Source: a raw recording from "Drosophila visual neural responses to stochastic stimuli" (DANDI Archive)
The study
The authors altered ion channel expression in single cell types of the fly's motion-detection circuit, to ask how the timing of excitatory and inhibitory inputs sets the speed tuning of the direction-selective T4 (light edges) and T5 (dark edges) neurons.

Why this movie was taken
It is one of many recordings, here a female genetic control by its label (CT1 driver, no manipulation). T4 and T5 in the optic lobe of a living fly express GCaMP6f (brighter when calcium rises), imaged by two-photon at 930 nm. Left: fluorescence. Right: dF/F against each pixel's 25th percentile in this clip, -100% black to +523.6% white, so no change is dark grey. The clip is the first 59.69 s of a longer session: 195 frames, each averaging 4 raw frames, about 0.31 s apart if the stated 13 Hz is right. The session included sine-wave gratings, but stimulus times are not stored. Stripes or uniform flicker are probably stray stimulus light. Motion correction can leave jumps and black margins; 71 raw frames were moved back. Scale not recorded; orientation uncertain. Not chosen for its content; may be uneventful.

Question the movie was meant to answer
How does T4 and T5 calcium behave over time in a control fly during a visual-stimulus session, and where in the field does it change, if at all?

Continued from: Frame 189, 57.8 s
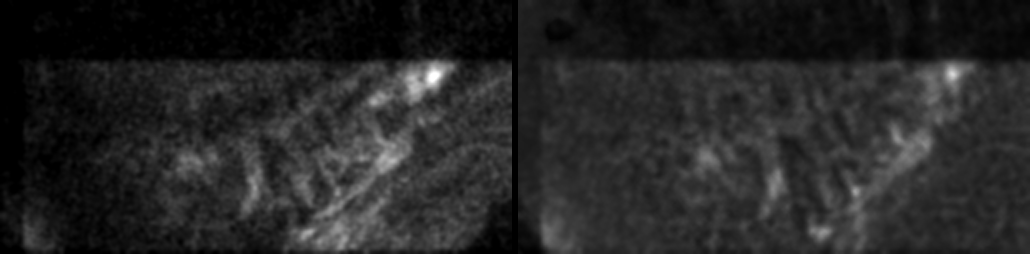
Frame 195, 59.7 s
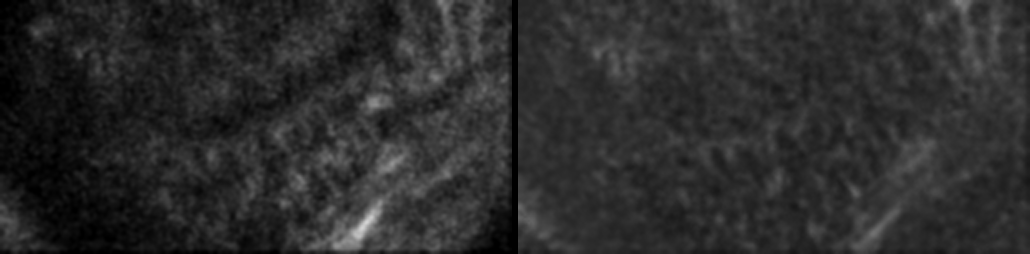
The T4/T5 neurites at the outer end of the bent process are clearing calcium after a local burst. Their cluster peaks at 58.2 s, then dims in place over about 1.5 s to a faint spot, a plausible decay of GCaMP6f and the calcium it reports. A smaller spot beside it stays visible, so a uniform loss of focus is unlikely, though a tilted change in depth could still contribute. The thick neurite below and the upright process in the meshwork fade too.

Meanwhile the straight bundle brightens, from 58.5 s to a peak at 59.1 s, after the cluster. It lies where strands brightened from 9.2 s, again following a burst at the end of the bent process, so the same fibres, perhaps axons, may be answering a repeated stimulus. A depth change could add to the brightness. Fine strands near the upper margin also stand above their own baseline once that tissue returns to view, so they are active or displaced, not merely returning.

The main band ends near rest, but the bundle and the upper strands are still raised. The timing is shared with other flies, which points to a visual cause; what was shown is not recorded.

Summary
T4 and T5 neurons detect motion by comparing delayed excitatory and inhibitory inputs. Known from other work, preferred-direction motion depolarises them and admits calcium, which GCaMP6f reports. Here most labelled neurites rested, interrupted by brief bouts. Sites near the bent process and the lower edge rose from 9.2 s. Then four waves crossed the slanted band in 1.3–2 s each: inward, toward the bent process, at 11.7–13.5 s and 24.0–25.5 s, and outward at 33.2–35.4 s and 45.5–46.8 s. A last bout began at 57.2 s and resembled the one at 9.2 s. Inward and outward waves used two separate, parallel rows of neurites. Five other flies in this dataset, four controls and one manipulated, were active at much the same times, and mostly in the same directions, some with little brain movement. The likely cause is a scripted visual stimulus, probably edges moving across neighbouring columns. Brain lurches accompanied several bouts and may have altered brightness, but do not explain the order.

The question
The movie answers much of it. Calcium is mostly at rest and rises for under one to about two seconds at each place. The largest changes lie along the slanted band: the lower row at 13.2 s, the upper row from 33.8 s to the two-armed group at 35.1 s. The upper patch, bent process, lower corner and straight bundle also change. Strong bouts recur about every 10–13 s, as travelling waves rather than whole-layer responses. No sustained, grating-like oscillation appears. Because stimulus content is not stored, speed tuning, T4 versus T5 identity and the exact layers cannot be assigned.

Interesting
1. Waves in opposite directions ran in two adjacent rows, in this fly and most others. In the lobula plate, neighbouring layers prefer opposite directions (layer 1 front-to-back, layer 2 back-to-front; PMC5582866), so the rows are probably two such layers, not one mixed population. Confidence: high for the geometry, moderate for the layers. Test: edges moving each way, with a depth stack and layer markers.

2. Within each same-direction pair, the second wave was weaker, and the faint background over dim tissue was higher between the two. If that is light from a brighter screen, the first wave could be a light edge driving T4 and the second a dark edge driving T5; related recordings use such edges to sort the two (PMC10522332). Confidence: low. Test: stored stimulus times, or T4-only and T5-only indicators.

3. The large lurches came about 0.3–1 s after calcium began to rise, at 12.0, 24.9, 34.2 and 57.8 s. The fly may have been trying to turn with the motion it saw, a behaviour that needs T4 and T5 (PMC10522332). Confidence: moderate for the order, low for the cause. Test: track behaviour, and repeat with muscles paralysed.

